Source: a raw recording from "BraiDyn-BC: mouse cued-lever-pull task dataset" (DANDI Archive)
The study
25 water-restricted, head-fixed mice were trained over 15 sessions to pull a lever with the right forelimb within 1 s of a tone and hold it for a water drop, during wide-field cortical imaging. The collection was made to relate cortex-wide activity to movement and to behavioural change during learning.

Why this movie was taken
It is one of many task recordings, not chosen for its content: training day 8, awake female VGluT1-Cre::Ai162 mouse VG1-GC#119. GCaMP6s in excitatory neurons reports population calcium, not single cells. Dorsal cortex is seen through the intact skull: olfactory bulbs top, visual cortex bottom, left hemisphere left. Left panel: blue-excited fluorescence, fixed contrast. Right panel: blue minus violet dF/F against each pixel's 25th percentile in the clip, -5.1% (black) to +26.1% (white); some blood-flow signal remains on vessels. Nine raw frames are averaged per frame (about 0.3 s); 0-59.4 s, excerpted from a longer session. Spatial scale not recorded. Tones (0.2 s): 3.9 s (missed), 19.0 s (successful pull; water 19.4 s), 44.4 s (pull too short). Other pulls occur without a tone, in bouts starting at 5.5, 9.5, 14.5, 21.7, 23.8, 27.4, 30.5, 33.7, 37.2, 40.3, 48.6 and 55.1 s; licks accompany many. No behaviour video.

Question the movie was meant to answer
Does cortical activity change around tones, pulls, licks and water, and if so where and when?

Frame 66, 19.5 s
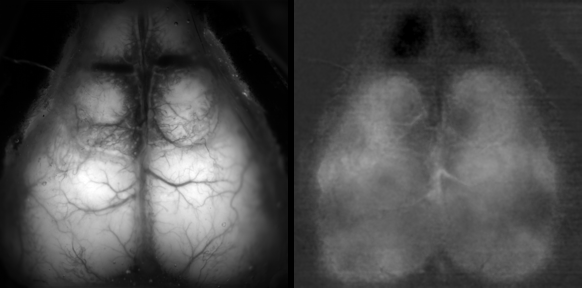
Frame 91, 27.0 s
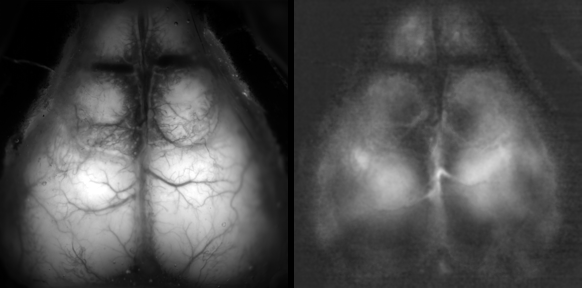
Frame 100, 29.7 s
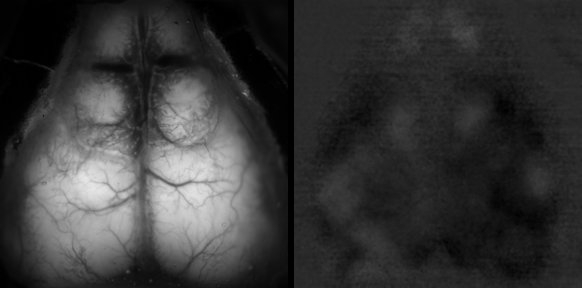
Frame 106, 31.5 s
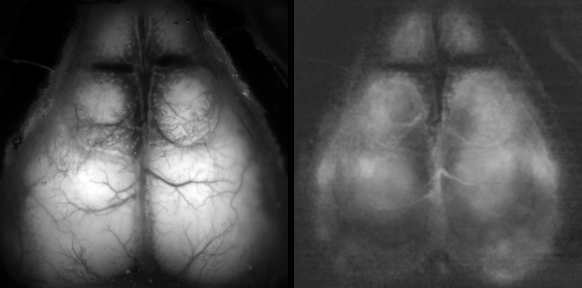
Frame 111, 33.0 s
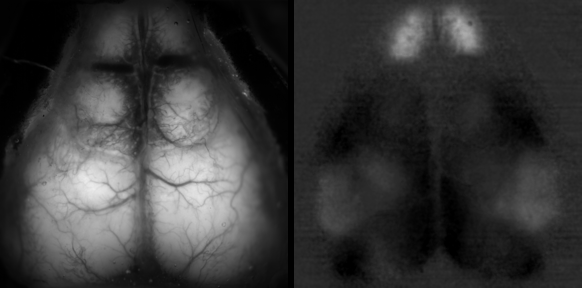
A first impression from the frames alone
Two different frontal patterns precede pulls: anterolateral near tones, more medial before some uncued bouts. At 18.6 s the frontal activity is compact and anterolateral, and the notes report the same site at 44.7 s; both precede tone-trial pulls. Before the uncued bouts at 14.5, 30.5 and 37.2 s the patches lie more medially (13.5, 30.3 and, from the notes, 36.6 s). The 18.6 s rise precedes its tone by about 0.4 s, so it cannot be a response to that tone; it may be anticipation of it or unrelated preparation for licking. Different action plans could recruit different frontal areas. The sample is two against three, and the notes report anterolateral rises before uncued pulls in this mouse a day earlier.

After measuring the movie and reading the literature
Two frontal patterns, but not cued versus uncued
In one mouse, either of two patches of frontal cortex, one to the side and one near the midline, can light up on both sides before a lever pull, but each was seen before pulls with and without a tone, so in these short clips the patch did not tell whether a pull was cued.

Mouse frontal cortex holds several motor fields. The anterolateral field is tied to licking and its preparation (PMC8285666, PMC10255067), and medial secondary motor cortex is often linked to self-started action (PMC10120783). The first reader proposed that this movie shows them used separately: anterolateral near tones, medial before some uncued pulls. The decisive test, a whole session with video, cannot be run here.

The two patterns are real. At 18.6 s the anterolateral site exceeds the medial one by 9 points and at 44.7 s by 20; at 30.3 and 36.6 s the medial site leads by 7 and 11. Templates taken from other days find six anterolateral and four medial events in three one-minute clips of this mouse.

The cue rule fails as a rule. Two of six anterolateral events precede cued pulls, three precede uncued pulls, and one has no pull for 1.9 s. One of four medial events precedes a cued pull, in the same 44.4 s trial that later shows the anterolateral pattern (Fisher p 1.0). So few events cannot exclude a bias. In the main clip both cued pulls do have an anterolateral event, day 3 leans weakly the same way, and day 7 leans the other way. Patch laterality does not differ by cue in this mouse or in three others.

Anterolateral events sit before pulls more than chance (5 of 6 against 2.0, p about 0.02; 4 of 5, p 0.04, without the one next to a bout) and not clearly around tones (3 of 6 against 2.0, p 0.30). Medial events are not above chance for either.

The rise before the 19.0 s tone could be timing. The tone comes after a 3-4 s wait that early pulls extend. But only 6 of 29 tones in six movies have a clear rise before them, and elapsed time did not predict anterolateral activity.

Could processing produce this? Averaging nine frames cannot create a second location, but it blurs timing by 0.3 s, mixes tone and pre-tone in frame 64, and can pull movement onset into the frame before a bout, as perhaps at 48.3 s. The baseline is the clip's own 25th percentile, so levels are relative; the patterns also differ frame to frame within a clip. The violet subtraction does not create the anterolateral rise. The display ceiling clips frame 150. One-minute excerpts limit the counts.

My explanation, about 60%, is that known kinds of frontal motor activity appear variably before pull-and-lick bouts, without cue status deciding which. What drives them is untested. Nearest opened paper: PMC9671502. The source paper's text, as read, does not separate cued from uncued pulls.

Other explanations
1. AL = cued plan, M = uncued plan. As a strict rule, refuted (3 of 6 AL events before uncued pulls; 1 of 4 M events before a cued one). As a weak bias, about 15%: the main clip and day 3 lean that way, day 7 the other.

2. Anticipation of the tone, or elapsed-time preparation, for part of the events: about 20%. Methods: the tone comes 3-4 s after a trial and an early pull adds 3-4 s, so elapsed time predicts it. For: frames 62-63 precede a tone; AL in the last two frames before a tone exceeds earlier baseline by more than 4 points at 6 of 29 tones in six movies, largest in mouse VG1-GC#85 at 17.2 s (AL +15.1, M +12.2, a broad rise). Against: 23 of 29 tones have no such rise; no matched-time control was run; AL-M does not follow time since last action (rho 0.25, p 0.18; uncued only 0.02, p 0.92).

3. Lick-first against pull-first: untestable. The strong cases start licking and pulling within about 0.2 s, below the 0.3 s frame.

4. Movement already begun below the 1 mm lever threshold: likely for 48.3 s, possible elsewhere; untested, and compatible with the main explanation.

5. Tone response at 44.7 s: plausible for that event, impossible for frames 62-63.

6. Artefact of processing: under 5%. See the full report.

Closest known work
Nearest opened: PMC9671502 (passages), wide-field imaging before self-initiated lever pulls in mice. Same: uncued pulls, cortex-wide calcium, activity before movement. Differs: the passages read do not contrast cued pulls or two frontal sites. Left as new: only the description, in one mouse, of two alternating frontal patterns (6 and 4 events).
- PMC10120783 (preprint, passages): M2 connectivity greater at spontaneous than motor-driven locomotion transitions. Same type of claim as the first reader's; differs in movement and measure.
- PMC7617973 (passages): ALM (1.7 AP, 2 ML), aM2 (1.5 AP, 0.6 ML) and pM2 as separate premotor areas; a plausible anatomy for the patches.
- PMC8285666 (passages): wide-field ALM activity before licking; much delay activity follows anticipatory movement.
- PMC10255067 (passages): ALM neurons change before spontaneous licks and respond in forelimb pulls, without a cue.
- PMC13738511 and PMC13746218 (only abstracts retrievable): phase of spontaneous activity at cue predicts lever pull in mouse cortex-wide imaging; spatial detail not checked.
- Chen et al. 2017, anticipatory map of mouse motor cortex: seen only as a citation, not opened.

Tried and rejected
- Cued vs uncued on AL-M: main p 0.044 and day 3 p 0.009 for the idea, day 7 p 0.06-0.11 against, pooled p 0.06-0.09 in the cued direction.
- Cued vs uncued on ROI-free laterality: null. This measure is sometimes captured by somatosensory signal.
- Pattern by cue at event level: Fisher p 1.0 at three settings; 9 to 12 events, so little power.
- AL-M against time since last action: no clear relation.
- Templates: day-7 scores in a check are circular; a check uses templates from other sessions only.
- M events before pulls: not above chance (p 0.14-0.22).
- Pre-tone rise over 29 tones: 6 above 4 points.
- ROIs in other mice were placed from estimated midline and frontal edge, so those values are rough.
- Searches for the lab's earlier lever-pull papers found no open copies.

